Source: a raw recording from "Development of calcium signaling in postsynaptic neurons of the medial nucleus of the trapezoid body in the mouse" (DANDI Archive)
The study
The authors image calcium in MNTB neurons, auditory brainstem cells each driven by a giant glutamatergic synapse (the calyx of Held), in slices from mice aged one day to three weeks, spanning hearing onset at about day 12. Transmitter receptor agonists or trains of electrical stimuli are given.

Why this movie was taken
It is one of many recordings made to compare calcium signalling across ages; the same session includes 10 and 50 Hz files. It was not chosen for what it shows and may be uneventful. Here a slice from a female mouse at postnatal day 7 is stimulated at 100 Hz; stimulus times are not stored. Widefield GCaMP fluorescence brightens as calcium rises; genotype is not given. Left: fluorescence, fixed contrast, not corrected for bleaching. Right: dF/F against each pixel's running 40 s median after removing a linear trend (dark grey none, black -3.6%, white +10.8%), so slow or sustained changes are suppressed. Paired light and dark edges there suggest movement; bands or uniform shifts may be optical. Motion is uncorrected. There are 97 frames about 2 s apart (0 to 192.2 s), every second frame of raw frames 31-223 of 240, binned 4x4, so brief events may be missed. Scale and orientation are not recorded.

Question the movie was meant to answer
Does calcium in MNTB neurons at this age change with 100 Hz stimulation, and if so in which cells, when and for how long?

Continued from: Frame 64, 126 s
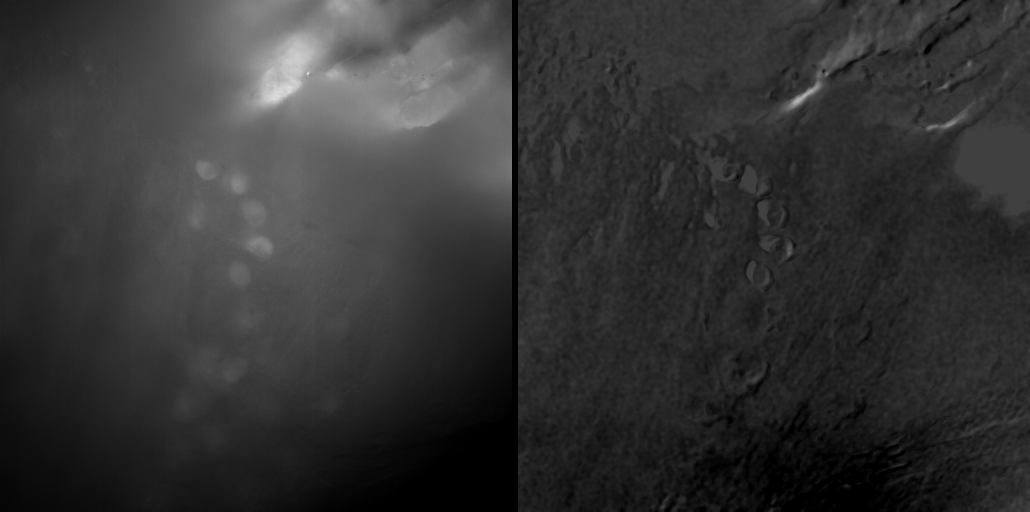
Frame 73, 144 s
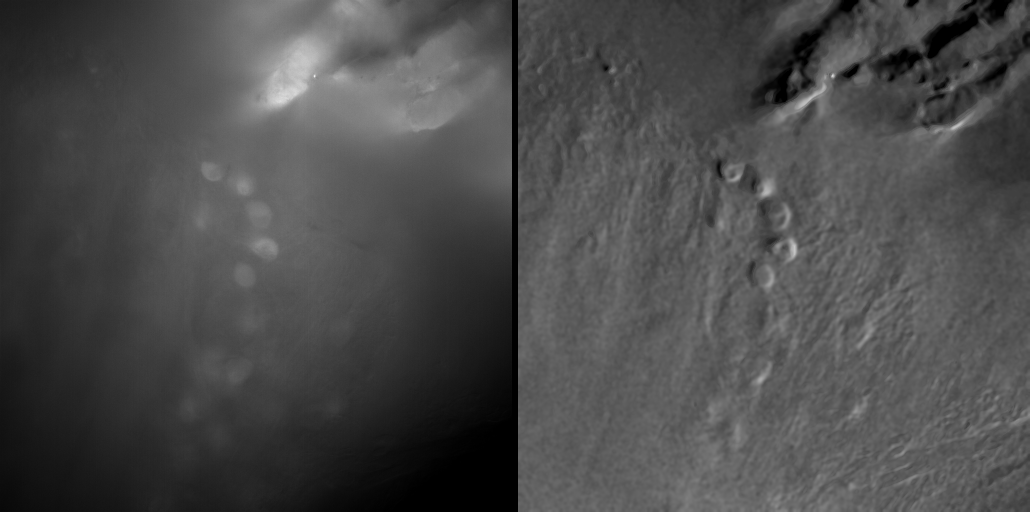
The neurons are carried into a new position and the field then brightens at once, but neither looks like a calcium response to the 100 Hz train. They hold nearly still until about 136 s; then the chain, the deeper cells and the very bright tissue all shift the same way, the chain by about a fifth of a cell diameter, mostly by 140 s. By 144 s most focused somata have dark trailing and pale leading edges.

The field stays dim from 126 s and is darkest at 142 s, then rises by about 5 to 8% in a single 2 s step at 144 s, after most of the movement is over. The step lifts cells and the tissue around them together, and no cell stands out as a rounded patch, so recovery of the light or focus lost since about 116 s explains it better than calcium entry. The lowest focused soma and some deeper patches look pale over part of their bodies, but they gain little over their surroundings once their displacement is followed; they are weak candidates that should persist without further movement.

This differs from the event at 100 s, which began before the tissue jumped, singled out particular cells and faded while they stayed displaced. The rise here therefore does not count against that transient.

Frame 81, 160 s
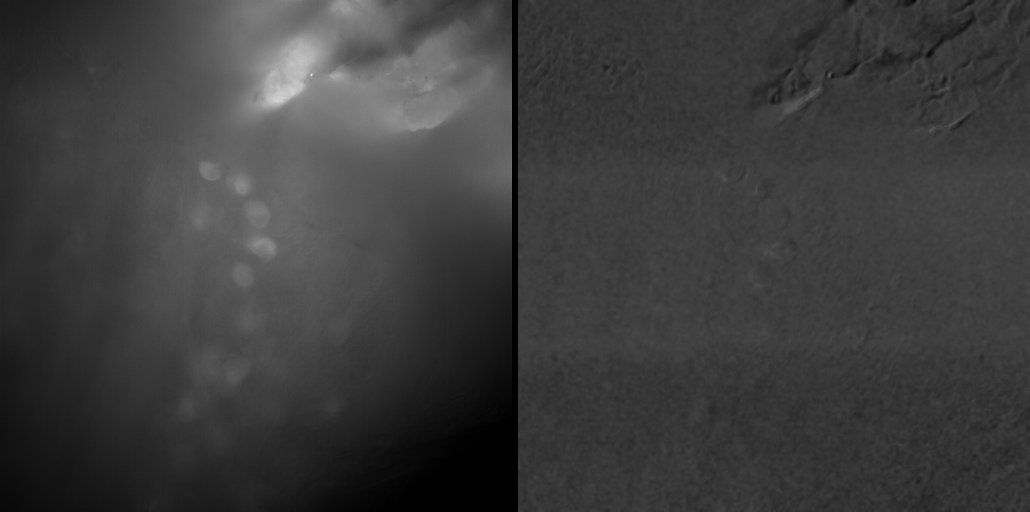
The neurons return toward their earlier position without showing a calcium response that outlasts the movement. The focused somata and the bright tissue slide back together by a small fraction of a cell diameter. The somata's paired rims weaken from about 150 s and are almost gone by 160 s, so much of the 144 s pattern was a reversible displacement.

The lowest focused soma, my weak candidate, stays pale through 150 s, then shrinks to a thin crescent as its neighbours' rims fade. Calcium clearance cannot be ruled out, but shared movement explains this better. The deeper cells lose their pale patches by 150 s, together with the relief in the streaked corner, which suggests that this part of the slice returned first rather than that those neurons extruded calcium. The strong paleness at both ends at 152 to 154 s crosses all tissue and is optical. Neither candidate therefore supports calyx recruitment by the 100 Hz train.

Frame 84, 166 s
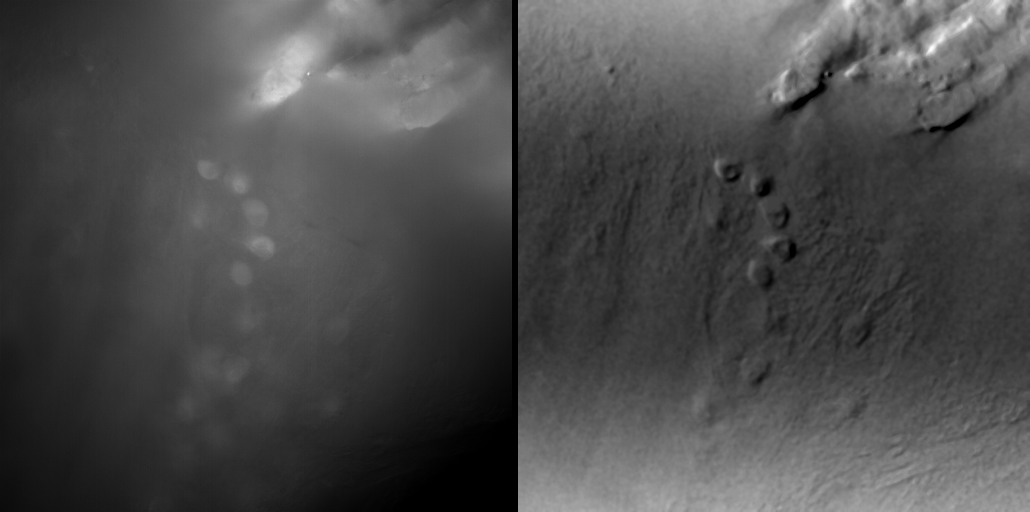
The neurons are carried off again almost as soon as they had settled, and none shows a calcium rise with the movement. Most of the shift falls between 160 and 164 s; by 166 s the pattern barely grows. The focused somata move together by a small fraction of a cell diameter, each gaining a pale leading rim and a dark trailing edge, while the whole chain keeps its relative GCaMP brightness. Deeper cells, the bright tissue and fine streaks in the neuropil, probably fibres or cell processes, gain edges in the same sense, so most of the slice shifts together.

No soma brightens across its whole body; several interiors are slightly dark, which displacement or defocus explains better than calcium loss. The strong paleness at both ends, present at 162 s, absent at 164 s and back at 166 s, crosses cells and background, so it is optical. Nothing resembles the transient at 100 s, when the neuropil and particular cells brightened together, so movement alone does not reproduce that pattern.

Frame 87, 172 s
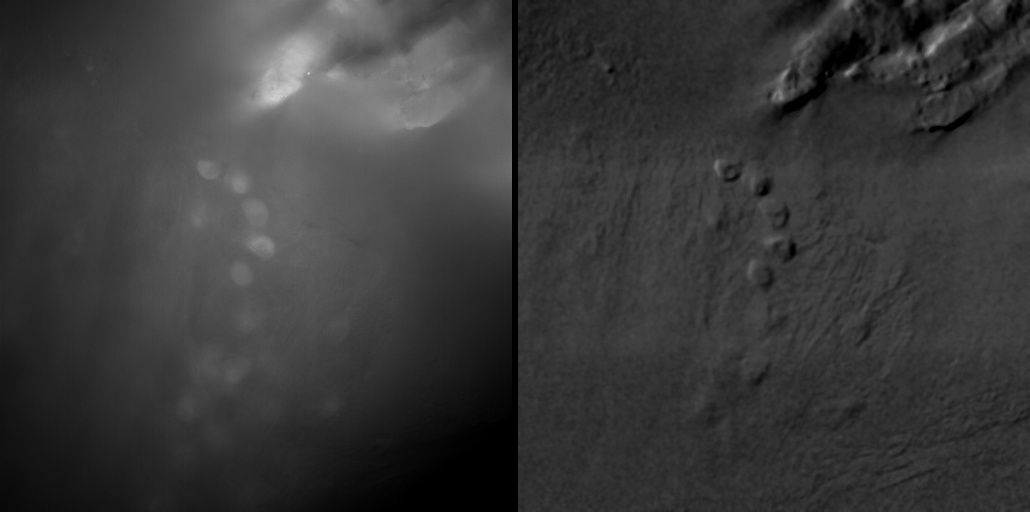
The neurons hold their displaced position and show no calcium rise over these 6 s. The focused somata keep the same pale leading and dark trailing rims, with steady GCaMP brightness relative to one another, and the bright tissue and fine neuropil streaks keep their edges, so the slice has probably paused after the shift at 160 to 164 s.

One deep cell at the lower end of the chain is the only local exception: its faint paleness, still present at 168 s, weakens at 170 s and has given way to a slightly dark patch by 172 s. Calcium clearance could produce such a fade, but this cell had a dark partner and is blurred, so a small local shift or focus change is at least as likely.

The paleness at both ends has alternated on and off in successive frames since 162 s, across cells and background alike. That regularity fits illumination flicker sampled by the camera, not rhythmic synaptic drive, and there is no second response like the one at 96 to 102 s.

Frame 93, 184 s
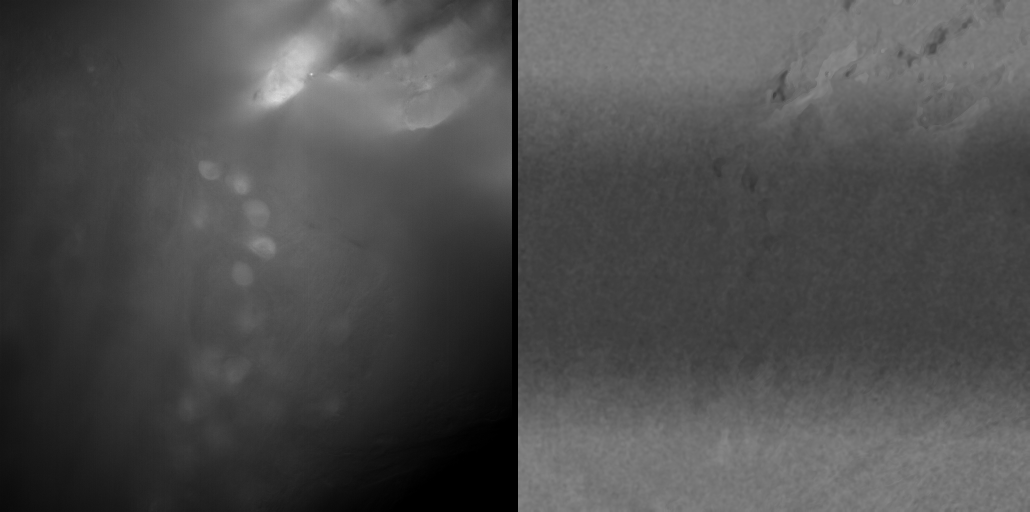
The neurons drift back from their displaced position and remain without a calcium response, now under conditions that make its absence easier to judge. The focused somata lose most of their paired rims between 172 and 176 s, together with the neuropil streaks. From 178 s they carry weak dark crescents on the opposite side, and the bright tissue's edges also reverse, so the slice moves slightly past its running baseline. The pause I inferred at 172 s was therefore short.

With little displacement left, the somata's interiors match the surrounding neuropil through 184 s. This argues against a large, lasting calcium rise beginning here, although small, brief or already sustained elevations could be missed. Deep cells show only faint pale patches with dark partners at 174 to 178 s, which soon fade, as movement or focus change predicts. The strong paleness at both ends at 184 s crosses all tissue and is optical; its strict alternation had already lapsed at 174 s. The neuropil stays flat too, so no second train response is evident.

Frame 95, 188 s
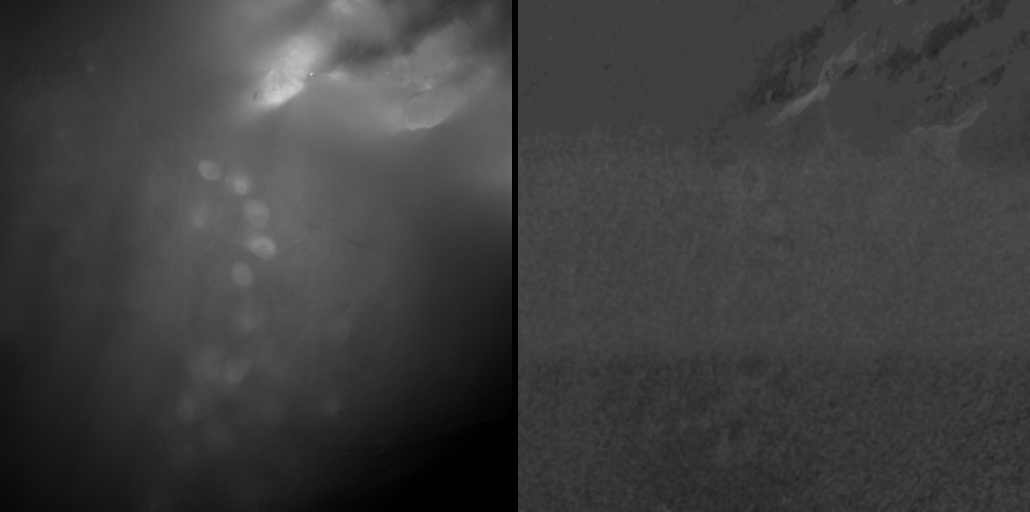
The neurons show no calcium response over these 4 s, and most have come close to rest relative to their running baseline. The dark crescents on the upper focused somata fade by 186 s, and the chain keeps its relative GCaMP brightness. The third soma down carries a faint pale outline at 186 to 188 s, but it barely exceeds the noise and its interior hardly differs from the neuropil, so residual movement or focus explains it at least as well as calcium entry.

The very bright tissue behaves differently: its paired light and dark edges strengthen as the somata's fade, so the slice probably still deforms locally there. Among the deeper cells, one small pale patch keeps a dark partner, again favouring displacement.

The paleness at both ends is gone by 186 s, and at 188 s the lower end turns slightly dark across cells and background alike, so neither reflects calcium clearance. With the focused somata nearly still, a large rise starting now should show; none does.

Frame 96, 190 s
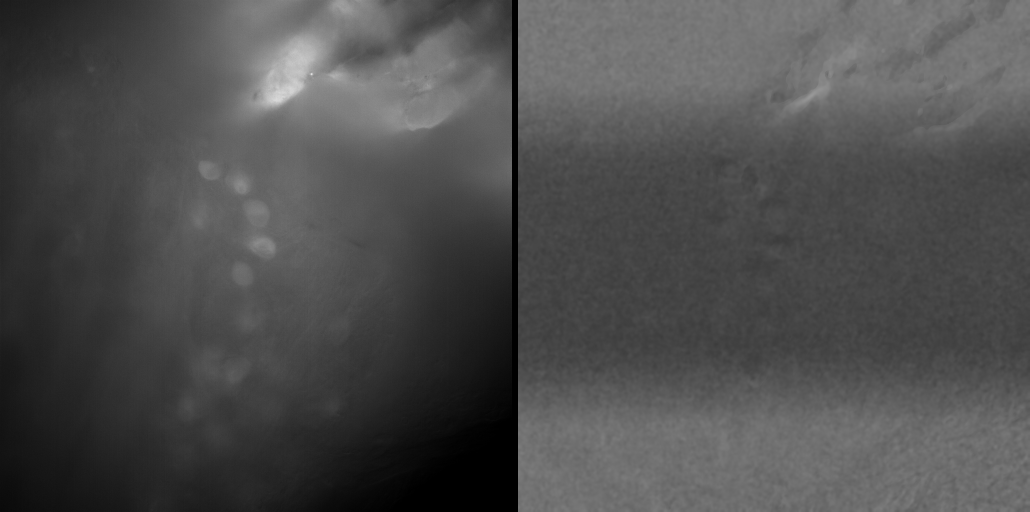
The neurons show no calcium response over these 2 s. The rise in dF/F forms smooth pale bands at both ends that cross deeper cells, bright tissue and dim corner alike, so it is optical rather than shared calcium entry.

The focused somata lie in the middle, which stays near baseline or slightly below. Several regain faint dark marks at their edges, clearest around the lower two, while the chain keeps its relative GCaMP brightness. A slight shift or focus change fits this better than faster calcium extrusion, so the cells' near-rest at 188 s was brief. The third soma's faint outline has not filled into a whole-body rise, which weakens it further as a response.

Among the deeper cells, the small pale patch and its dark partner no longer stand out, and no cell rises above the band, though a weak response could be hidden there. The broad neuropil rise seen at 96 to 102 s has no counterpart here.

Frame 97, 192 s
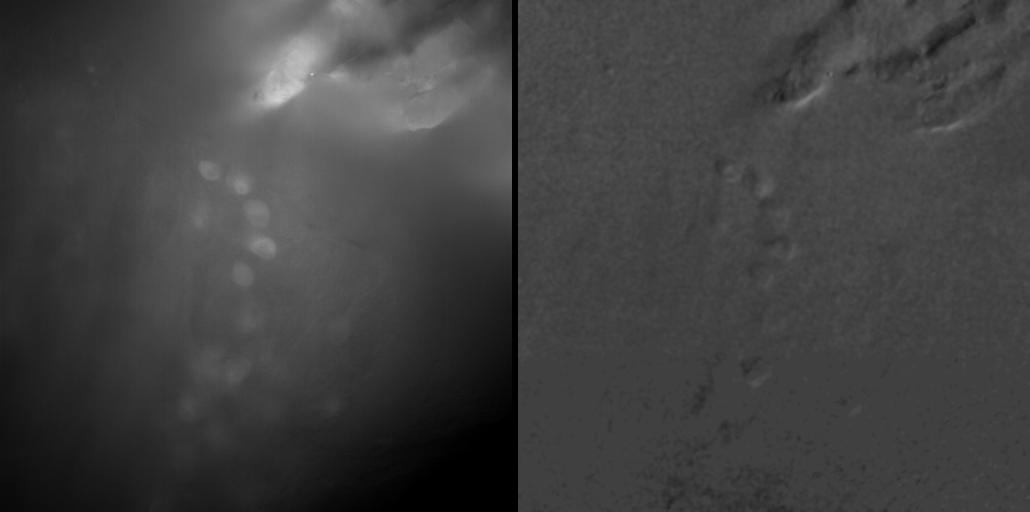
The recording ends with the neurons being displaced again and no new calcium response. The focused somata regain dark rims on one side and pale rims on the other, strongest in the upper cells and the fourth soma. The bright tissue gains sharper edges in the same sense, so much of the slice is probably shifting together. The end bands vanish from cells and background alike, confirming that the paleness at 190 s was optical.

With the band gone, the deeper cells show no hidden whole-body rise. One below the chain has a dark side facing a thin pale rim, and other dark patches lie in blurred tissue, fitting displacement or defocus better than calcium extrusion.

Over the whole movie, one event looks like a response to the 100 Hz train: at 96 to 102 s the neuropil, the isolated cell beside the chain and at least one deeper cell brightened together, then faded. Comparable slices from other mice in this study show a similar broad rise with a few brighter somata. The stimulus time is not stored, so the link is probable, not proven. Most focused somata showed no rise of their own; small, brief or slow responses there could be missed, so their calyces need not have failed.

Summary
MNTB principal neurons are normally each driven by one calyx of Held. From other work, its glutamate opens AMPA and NMDA receptors, calcium also enters through voltage-gated channels, and buffers, pumps and exchangers clear it. A 100 Hz train could make entry outpace clearance.

Here one calcium response is likely. At 96 s the neuropil began to brighten; by 100 s it was up about 7%, an isolated cell beside the chain about 10%, and a deeper cell below the chain about 12%. The two cells exceeded their surroundings even when their movement was followed. The isolated cell merged with the neuropil by 102-106 s, and the neuropil kept a 1-2% tail to about 116 s. The five or so focused somata rose only with the tissue around them.

Slice movement complicated the rest: the cells shifted at 26-46 s, crept from about 70 s, jumped at 96-98 s and moved again at 118-126, 136-142 and 160-164 s, with partial returns between and a last small shift at 192 s. Fluorescence fell across the field from about 116 s and recovered in one step at 144 s without singling out cells, and the bands at both ends were optical.

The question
Probably yes. Calcium rose once, in the neuropil and a few neurons: clearly in the isolated cell, probably in one deeper cell, and not separably in most of the focused somata. It began at about 96 s, peaked at 100 s and was largely over by 102-106 s. Other slices in this study make the reading stronger: another P7 slice given 100 Hz brightened broadly by about 8%, with a few somata near 12%, at 92-98 s of an equivalent clip, and a P8 slice given several trains did so at 60, 120 and 180 s with little movement. Caution remains because stimulus times are not stored, the jump at 96-98 s overlaps the rise, and part of the broad haze could be focus or illumination. A third P7 slice showed only a weak rise mixed with movement. Neuropil signal cannot be assigned to axons, calyces or dendrites, and brief or sustained changes could be missed.

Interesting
1. The neuropil brightened first and almost as much as the responding cells, while most focused somata showed nothing of their own. The train may recruit only some calyces, or may load fibres and calyces directly; widefield blur may also spread light from deep somata. I am fairly confident of the pattern and unsure of the cause. Glutamate receptor blockers during the same train, with an indicator restricted to MNTB neurons or confocal sectioning, would separate these.

2. The somata differ in resting GCaMP brightness. The order broadly persists, but the two uppermost lost about a fifth to a quarter of their contrast over the first 80 s. Bleaching, drifting focus or a slow fall in calcium could cause this; I am confident of the loss but not of its cause. A calcium-insensitive co-expressed marker, or calibration with ionophore at minimum and maximum calcium, would help.

3. The slice deformed unevenly as the response began: the deeper cells moved about twice as far as the chain, and the very bright tissue hardly moved. Electrode movement, swelling or perfusion could cause this. I am fairly sure of the uneven movement and unsure of any link to stimulation. Logging the stimulus and perfusion, with faster imaging and sham trains, would test it.

